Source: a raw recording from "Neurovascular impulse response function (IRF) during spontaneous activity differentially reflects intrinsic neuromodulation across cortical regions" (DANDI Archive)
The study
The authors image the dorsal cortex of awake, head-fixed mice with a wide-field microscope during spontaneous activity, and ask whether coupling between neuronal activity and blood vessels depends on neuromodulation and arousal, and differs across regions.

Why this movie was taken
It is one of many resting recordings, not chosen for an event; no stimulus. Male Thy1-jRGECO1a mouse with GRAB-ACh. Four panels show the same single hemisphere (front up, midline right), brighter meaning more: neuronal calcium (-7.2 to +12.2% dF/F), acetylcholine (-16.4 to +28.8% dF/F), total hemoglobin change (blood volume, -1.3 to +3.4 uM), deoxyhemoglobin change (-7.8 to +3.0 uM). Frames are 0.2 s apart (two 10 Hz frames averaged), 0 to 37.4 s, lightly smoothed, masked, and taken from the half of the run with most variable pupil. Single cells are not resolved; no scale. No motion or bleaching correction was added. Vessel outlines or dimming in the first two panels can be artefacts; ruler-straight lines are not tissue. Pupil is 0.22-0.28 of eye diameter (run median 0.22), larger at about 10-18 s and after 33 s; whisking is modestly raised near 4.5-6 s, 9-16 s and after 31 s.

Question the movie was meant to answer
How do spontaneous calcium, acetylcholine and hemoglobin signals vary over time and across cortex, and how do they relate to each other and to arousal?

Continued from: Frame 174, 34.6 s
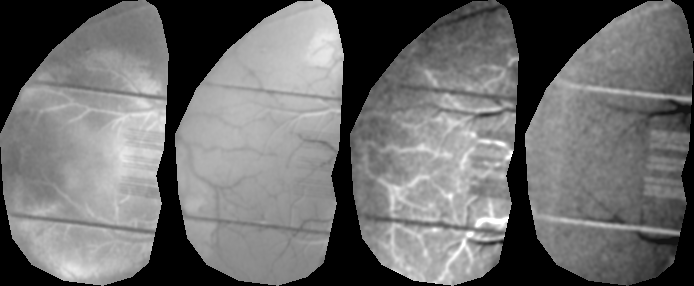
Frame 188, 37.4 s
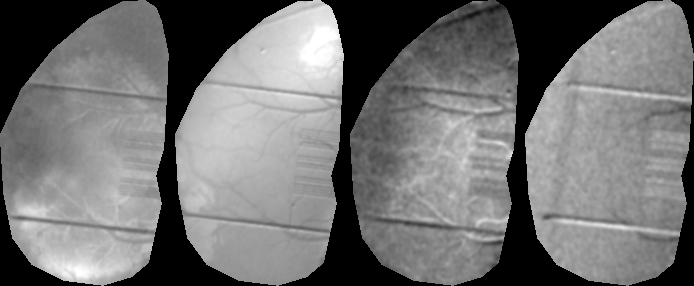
The third hyperemia has a second surge and then wanes while the animal is still aroused, so continued cholinergic tone again fails to hold the vessels open. Posterior arterioles lose their blood steadily from 34.6 s and are empty by about 36.6 s. Central and frontal arterioles relax until about 35.2 s, then refill to a second peak at 36.0-36.4 s, roughly a second after calcium rises again in medial frontal and medial central cortex from 34.8 s and in a lateral-central focus, probably somatosensory, that peaks near 35.6 s. The refilling where firing was renewed, and not posteriorly, favours local coupling. The branches then fade, and by 37.4 s only faint branches, medial tissue and draining veins remain elevated.

Deoxyhemoglobin stays low until 35.6 s, most in midline veins, then partly rebounds by 36.0 s. Those veins stay relatively low until about 37.0 s, supporting a real washout, although the abrupt whole-hemisphere rebound suggests some movement.

The focus persists at 36.0 s after this rebound, so it is probably neuronal. Frontal and lateral firing then fades, while posterior cortex, probably visual, brightens strongly by 37.4 s as its blood volume stays low; any vascular response would fall after the recording ends.

GRAB-ACh rises to about 35.4 s and then nearly plateaus, highest frontally, fitting sustained whisking and a larger pupil.

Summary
Pyramidal neurons, cholinergic axons and vessels alternate between quiet and aroused states. In quiet periods (0-3 s, 18-31 s), GRAB-ACh is low, with brief 5-6% pulses (22.4, 24.2, 28.2 s), and deoxyhemoglobin is mostly high. Neurons still fire locally, and brief silences recur in frontal and lateral cortex. Arousal shifts near 3.8, 9.6 and 32 s bring rising acetylcholine and broad calcium activation. About a second later pial arterioles probably dilate, posterior and central branches first and frontal ones about 0.2 s later. Draining veins then lose deoxyhemoglobin as oxygenated blood arrives.

This produced three hyperemias: 4.2-7.5 s, 10.2-17.5 s (peaks near 11.2 and 14 s, with only partial relaxation between) and 33.4-37 s (arteriolar peaks near 34.2 and 36.2 s). Blood lingered in medial tissue and veins (16.8, 37.4 s). At each arousal onset the midline veins lost blood (3.8, 9.6, 32.8 s), probably real venous emptying, as reported when other mice start to run (PMC11931294), with movement adding to the whole-field steps. The sharp deoxyhemoglobin plunges at 11.6 and 13.0 s remain ambiguous.

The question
The movie answers it partly. Acetylcholine varies slowly and broadly and correlates with pupil size (r about 0.86 in 1.5 s bins) at least as well as with whisking (0.75). Calcium is faster, regional and closer to whisking. Across the hemisphere, blood volume follows calcium by about 1.2 s and acetylcholine by about 0.6 s. Large hyperemias occur only when broad calcium activation and raised acetylcholine coincide; quiet periods show smaller global rises (19.6, 22.4, 24.8 s). Lateral calcium patches during low acetylcholine (29.6, 31.2 s) evoke no comparable hyperemia, and high acetylcholine does not hold vessels open (15.8, 37.4 s). Across regions, blood volume rises most where calcium rises most (medial central) and least in anterior frontal cortex, where acetylcholine rises most. So local activity better predicts where vessels fill, while arousal may set when. Because the two rise together, their effects cannot be separated. In another recording of this mouse, acetylcholine and blood volume were nearly uncorrelated, so the link is not fixed. Movement, absorption and the few episodes also limit the answer.

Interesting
1. Frontal GRAB-ACh is lowest at rest (0, 31.2 s) and highest in arousal (15.8, 37.4 s): it swings about 45% dF/F, against 16% posteriorly. Because dF/F is relative, this means larger swings, not lower resting tone. Another mouse showed the same gradient, but another recording of this mouse did not, so denser input or more sensor cannot be the whole explanation. I am confident of the pattern here, not of its cause. Test with a ligand-insensitive sensor, expression maps and axon imaging across runs.

2. Calcium silences recur at 26.4, 27.0-27.2 and 27.6-28.0 s, separated by brief rebounds and shifting among anterior-lateral, medial and lateral cortex, without matching hemoglobin patches. They could be local down-states of quiet wakefulness. I am moderately sure. Test with multisite electrophysiology and EEG.

3. Renewed firing has unequal vascular effects: at 14.4-15.6 s it is followed by only a faint refilling (16.4-16.8 s), yet at 34.8-35.6 s by a clear second filling of central and frontal arterioles (36.2 s). Already dilated vessels near their limit, or noradrenergic constriction, could explain the first case. The timing is fairly clear, the mechanism speculative. Test with two-photon diameter and flow imaging, noradrenaline sensors and adrenergic blockers.

